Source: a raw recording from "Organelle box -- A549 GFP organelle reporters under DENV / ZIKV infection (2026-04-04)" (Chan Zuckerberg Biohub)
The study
Live human lung adenocarcinoma cells (A549), each well carrying one GFP-tagged organelle marker, were imaged in 3D on a spinning-disk confocal, uninfected or infected with Dengue or Zika virus, with one well per condition for this marker. The collection allows organelles and cell shape to be compared across conditions over time.

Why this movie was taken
It is one of nine fields from the Zika well (C6) with the ribosome marker; nobody chose it for what it shows, so it may be uneventful. Left: GFP-tagged RPL36 (ribosomes), a maximum projection that may not span the cells' whole depth, shown reduced in size with gamma 0.7 and fixed contrast; the brightest parts can saturate. Right: one plane of label-free phase from brightfield, same field. 0.352 µm per pixel. Five frames, at 0, 6, 12, 18 and 24 h after the first; filming began a few hours after virus was added, dose not given. No channel shows which cells are infected. Cells can move, divide or detach unseen between frames. Bleaching, drift and focus are uncorrected. Fields of one well may overlap and are not independent replicates.

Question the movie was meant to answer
Over 24 h in a Zika-exposed well, do the brightness and distribution of the RPL36 signal, or the number, shape and appearance of the cells, change, and if so when?

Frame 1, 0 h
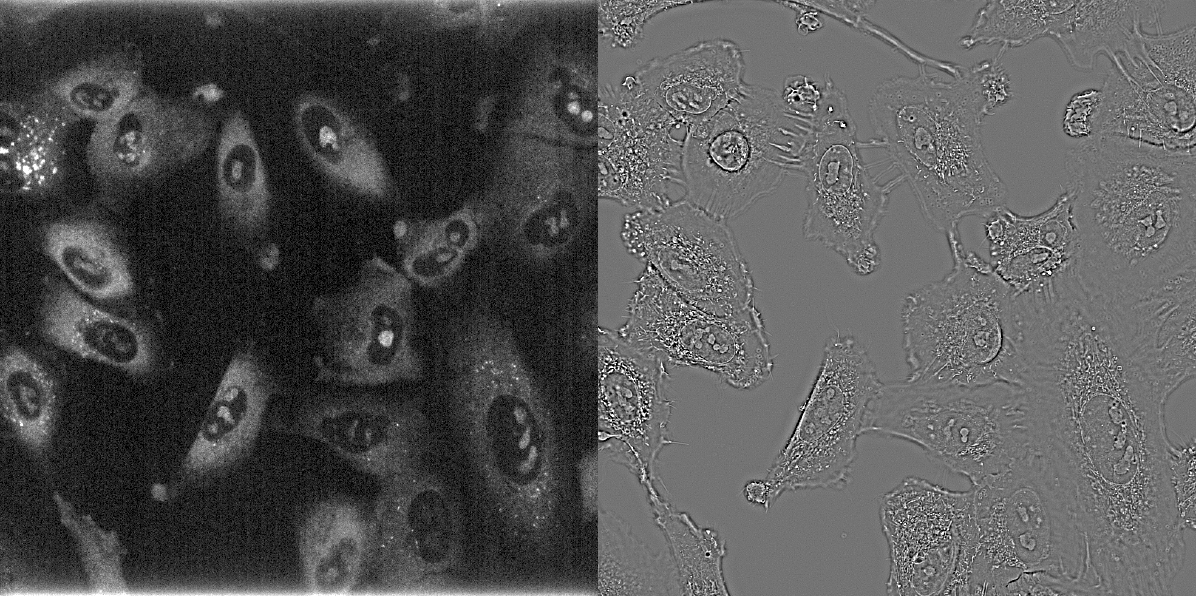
These A549 lung epithelial cells carry GFP on RPL36, a protein of the large ribosomal subunit, so the marker follows ribosomes from assembly to use. RPL36 is made in the cytoplasm, imported into the nucleus, built into pre-60S particles in nucleoli and exported to translate mRNA. The frame fits that circuit: most cells show labelled nucleoli inside a dark nucleoplasm, surrounded by diffuse cytoplasmic signal from ribosomes too small and dense to resolve, perhaps with some unassembled protein.

Zika's RNA genome must be translated by these ribosomes, largely at the ER, where the virus also builds its replication sites. The experiment asks whether infection eventually alters ribosome abundance or placement, nucleolar form, or cell survival.

A few hours after virus addition, most cells are spread and attached in a sparse layer, with thin protrusions and contacts, and phase shows intact nuclei with nucleoli and granular cytoplasm. I see no widespread rounding or large vacuoles. Cells already differ in marker level and nucleolar shape, from one compact body to several lobes. Several have perinuclear puncta, and one at the edge is packed with bright ones, possibly lysosomes, aggregated tag or autofluorescence. None of this identifies an infected cell.

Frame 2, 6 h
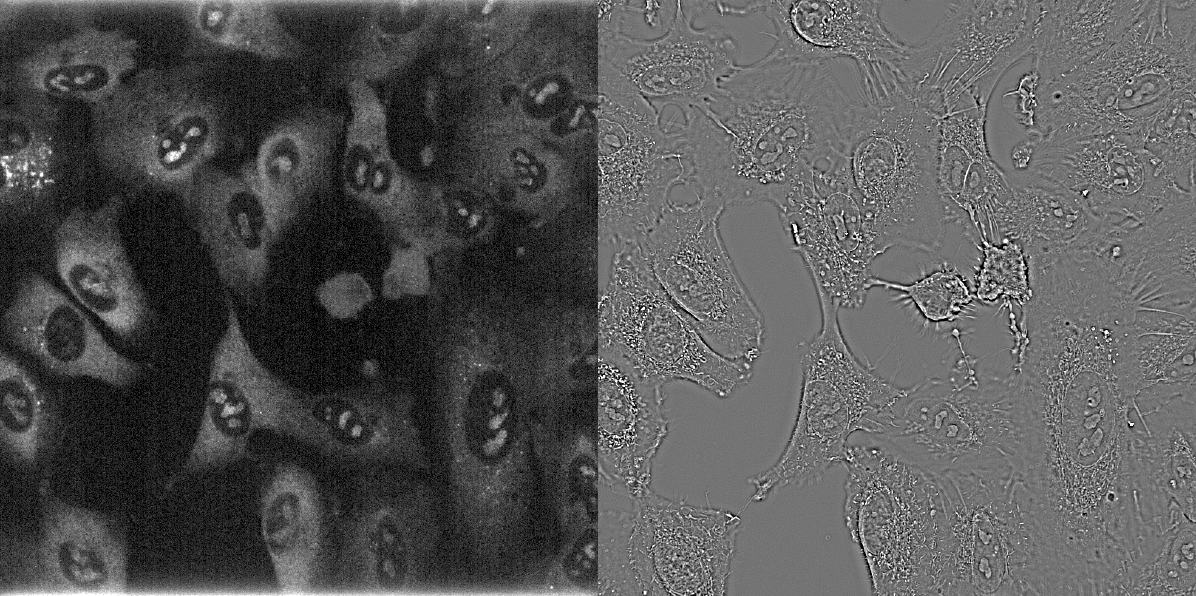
Through this interval the ribosome-making circuit stays intact in most cells: RPL36 still concentrates in nucleoli and fills the cytoplasm, with no consistent shift in brightness across the field. Nucleolar outlines differ from cell to cell, but many cells have moved, so I cannot follow each one. In the lower cell of the close pair the nucleoli have faded almost into the nucleoplasm, either because they are being dismantled before division or because they lie outside the imaged depth. Puncta have thinned there and in the large spread cell, where about half remain, but persist in the bright cell at the edge.

The layer is fuller, with roughly 28 cells or nuclei against 19 before, as cells spread and meet across former gaps, probably through migration plus division. Two closely apposed nuclei with similar nucleoli could be recent daughters or a binucleate cell.

The clear exception is two neighbouring compact, spiky cells, each about 250 µm², with nearly uniform RPL36 and no distinct nucleus or nucleoli. They sit about where one spread cell of over 800 µm² lay at 0 h. Daughters just out of mitosis, before nucleoli re-form and the cells flatten, are the likeliest reading, and uninfected cells in the control well form matching pairs. Retracting, stressed cells remain possible. Zika is not needed to explain them, and widespread damage is not visible.

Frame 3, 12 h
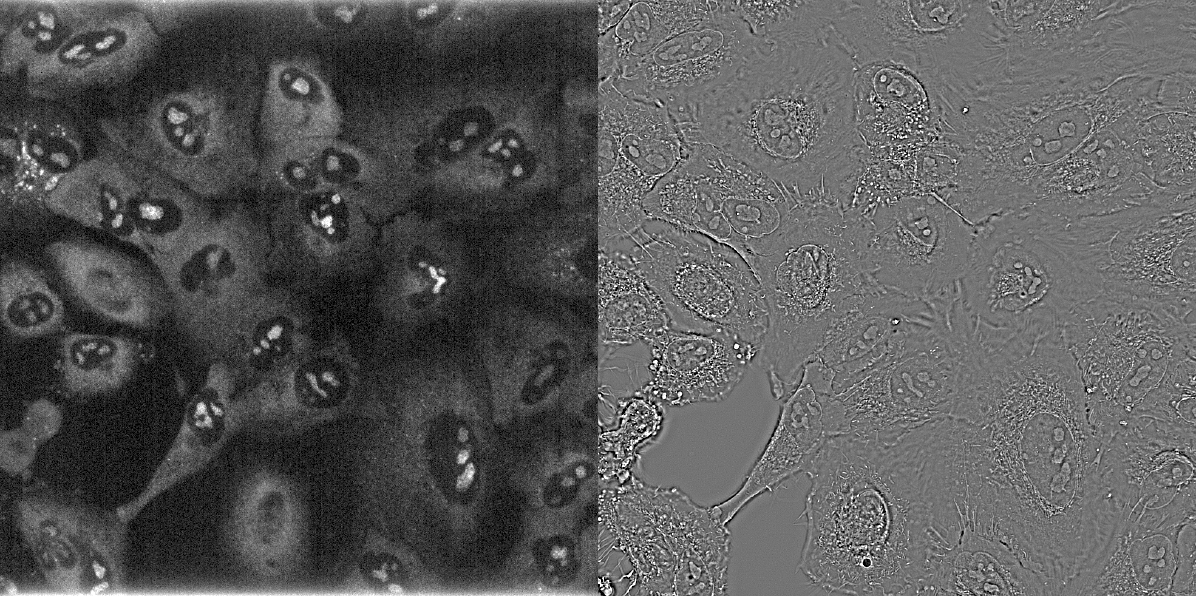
Ribosome assembly continues: nearly every nucleus whose interior is clear still has RPL36-rich nucleoli, with labelled cytoplasm around them. Nucleoli stand out more in several cells; in the large spread cell they are about half again as bright as at 6 h, and its cytoplasmic puncta are gone. Flattening could thin cytoplasmic signal, but production may also differ between cells; this is not field-wide and does not point to Zika.

Nuclear shape has begun to change. In the newly covered area, one isolated spread cell has a C-shaped nucleus wrapped around a grainy, RPL36-rich mass about 10 µm across, another nucleus curves around a similar mass, and a third is folded. Zika can gather ER-derived replication sites on one side of the nucleus in A549 cells (PMC13288479), but ordinary thick perinuclear cytoplasm could also do this, since uninfected cells here sometimes have similar nuclei.

The layer has closed over most of the central gap. The two spiky cells are no longer recognizable and spread cells with strong nucleoli occupy the area, which favours daughters re-forming nucleoli and flattening. Two closely apposed rounded bodies with nearly uniform RPL36 now sit at the remaining gap by the edge, probably another late division, though dying cells are possible. One spindle-shaped cell hides its nucleus in RPL36, yet phase shows it intact. The edge cluster keeps its bright puncta. Widespread damage remains absent.

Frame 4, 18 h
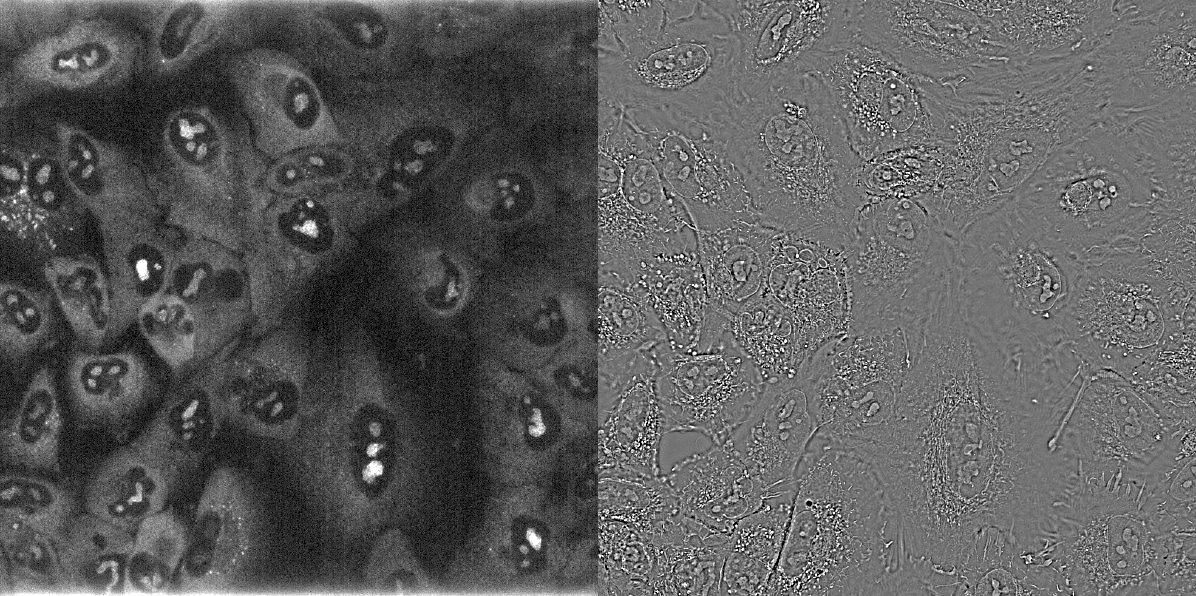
The cells keep making ribosomes while the layer all but seals: RPL36 still fills nucleoli in most nuclei, and only a small hole remains of the gap by the edge. The two rounded bodies there are gone without leaving fragments, and spread cells with nucleoli occupy the area. Division followed by flattening explains this best, though detachment and replacement cannot be excluded.

What stands out now is nuclear shape. Several neighbours near the former gap have folded or lobed nuclei, with labelled cytoplasm pushing into them, and one has a ribosome-free compartment without a nucleolus beside its nucleolus-bearing lobe, perhaps a nuclear lobe or a vacuole; phase shows small round vesicles beside that nucleus. The C-shaped nucleus seen at 12 h persists around its RPL36-rich mass, and another well-spread cell now has a rounder, grainy mass pressed into its nucleus. Zika-infected cells build large perinuclear clusters of ER (PMC10754076), which could indent a nucleus and hold ribosomes. Crowding could fold the packed nuclei but fits the isolated spread cells less well. Folded nuclei also occur in the uninfected well, so this is only a possible viral effect.

Some nucleoli are very bright and compact, those of the large spread cell most of all, while others stay dim, with no uniform shift. The edge cluster's puncta look more scattered. Widespread death is still not visible.

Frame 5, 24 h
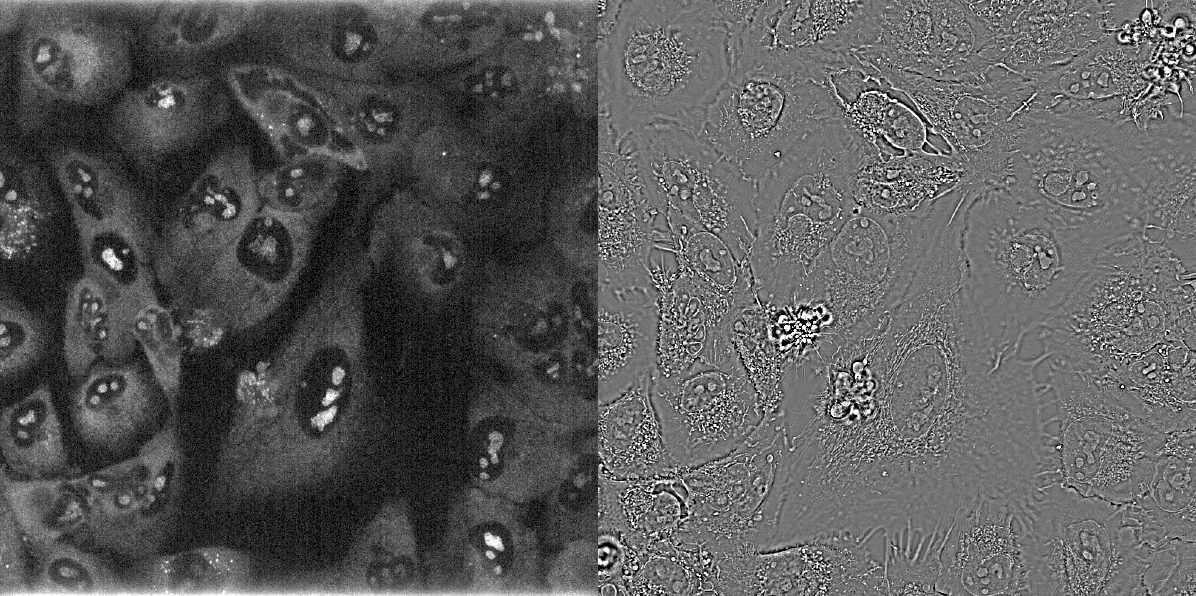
Some cells are now dying, the first clear damage in this field. Two clumps of blebbed fragments sit near the former gap, with another at the far edge: strongly refractile in phase, they hold patchy, punctate RPL36 and no nucleus or nucleolus. Fragmentation into membrane-bound pieces suggests apoptosis, reached within these six hours. The central two lie close to where a lobed-nucleus cell and a puncta-bearing cell were at 18 h, so those may be the cells lost, although migration breaks the link.

Another cell has pulled in to a sharp, spiky outline, with RPL36 rimming dark, ribosome-poor spaces around its nucleus. A cell at the edge has a smaller clear crescent beside its nucleus. These cells may be retracting and vacuolating; ER-derived vacuoles are reported in other Zika-infected cells (PMC6971992).

Most cells still build ribosomes in distinct nucleoli, including the large cell beside one clump, with no uniform brightness shift. The losses go with the virus well: two other Zika fields also show dying cells by 18 to 24 h, whereas three uninfected fields show no such clumps through 24 h. That supports viral killing, although there is one well per condition, and no marker shows that these cells were infected. It would also be early for Zika in A549 cells, where one study found apoptosis only from about 48 h (PMC6912272).

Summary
RPL36 enters the nucleus, joins pre-60S particles in nucleoli and leaves in ribosomes that translate in the cytoplasm, where Zika must also translate its genome. Labelled nucleoli and diffuse cytoplasmic signal persist in most cells at every time point. This indicates that the arrangement is maintained, but it does not measure ribosome output.

From 0 to 18 h, the cells turn a sparse layer into a nearly closed one. Countable cells rise from roughly 19 to about 35, mostly by 12 h, through division, migration or both. Compact cells without visible nucleoli appear as a pair at 6 h, and a rounded pair at the edge at 12 h. Neither is recognizable in the next frame, and uninfected cells form similar pairs, so mitosis is the likeliest reading.

C-shaped and folded nuclei, some around an RPL36-rich mass, appear by 12 h and stand out at 18 h. By 24 h, three clumps of fragmented material, probably apoptotic cells, are present, and another cell has a spiky outline and ribosome-poor spaces. Most cells remain attached, with intact nuclei.

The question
The movie answers this partly. RPL36 shows no field-wide change in nucleolar brightness, and cytoplasmic signal shifts little. Nucleoli brighten in individual cells from 12 h, but the uninfected well also has very bright nucleoli, and saturation, flattening and projection limit the comparison.

Cell number and spreading clearly increase, with little or no net loss at 24 h (about 33). Some nuclei look abnormal from 12 h, but uninfected fields contain folded nuclei too. Fragmented cells and the retracted, spiky cell first appear at 24 h, so this damage became visible between 18 and 24 h. Two other Zika fields also show dying cells by 18 to 24 h, while three uninfected fields show no such clumps. Death therefore goes with the Zika well, but there is one well per condition, the uninfected fields compared began sparser, and no marker identifies infected cells.

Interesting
1. One large spread cell, probably the same in all frames, keeps a row of nucleoli that brighten from 12 h to at least twice their starting signal, while its cytoplasmic puncta halve by 6 h and are gone by 12 h. It may import more RPL36 or export pre-60S particles more slowly. Identity is fairly sure, cause is not. Frequent imaging, unsaturated 3D quantification and nascent-rRNA labelling would help.

2. Some nuclei curve around a grainy, RPL36-rich mass from 12 h, neighbouring nuclei fold at 18 h, and one cell has a ribosome-free compartment without a nucleolus. Zika gathers replication sites on one side of the nucleus in A549 cells (PMC13288479), so viral membranes could press on nuclei, as could crowding or abnormal division. The shapes are clear, the viral link weak, because uninfected cells show similar ones and their frequencies were not compared. DNA, lamin, ER and viral-protein staining, with density-matched uninfected cells, would test it.

3. In the spiky cell at 24 h, RPL36 rims dark spaces around a nucleus that still looks intact in phase. These may be swollen ER vacuoles, or gaps left by retraction. Cells with similar rimmed spaces appear in another Zika field. I am confident of the exclusion, not its cause. ER and membrane markers, with imaging every few minutes, would separate them and show whether death follows.

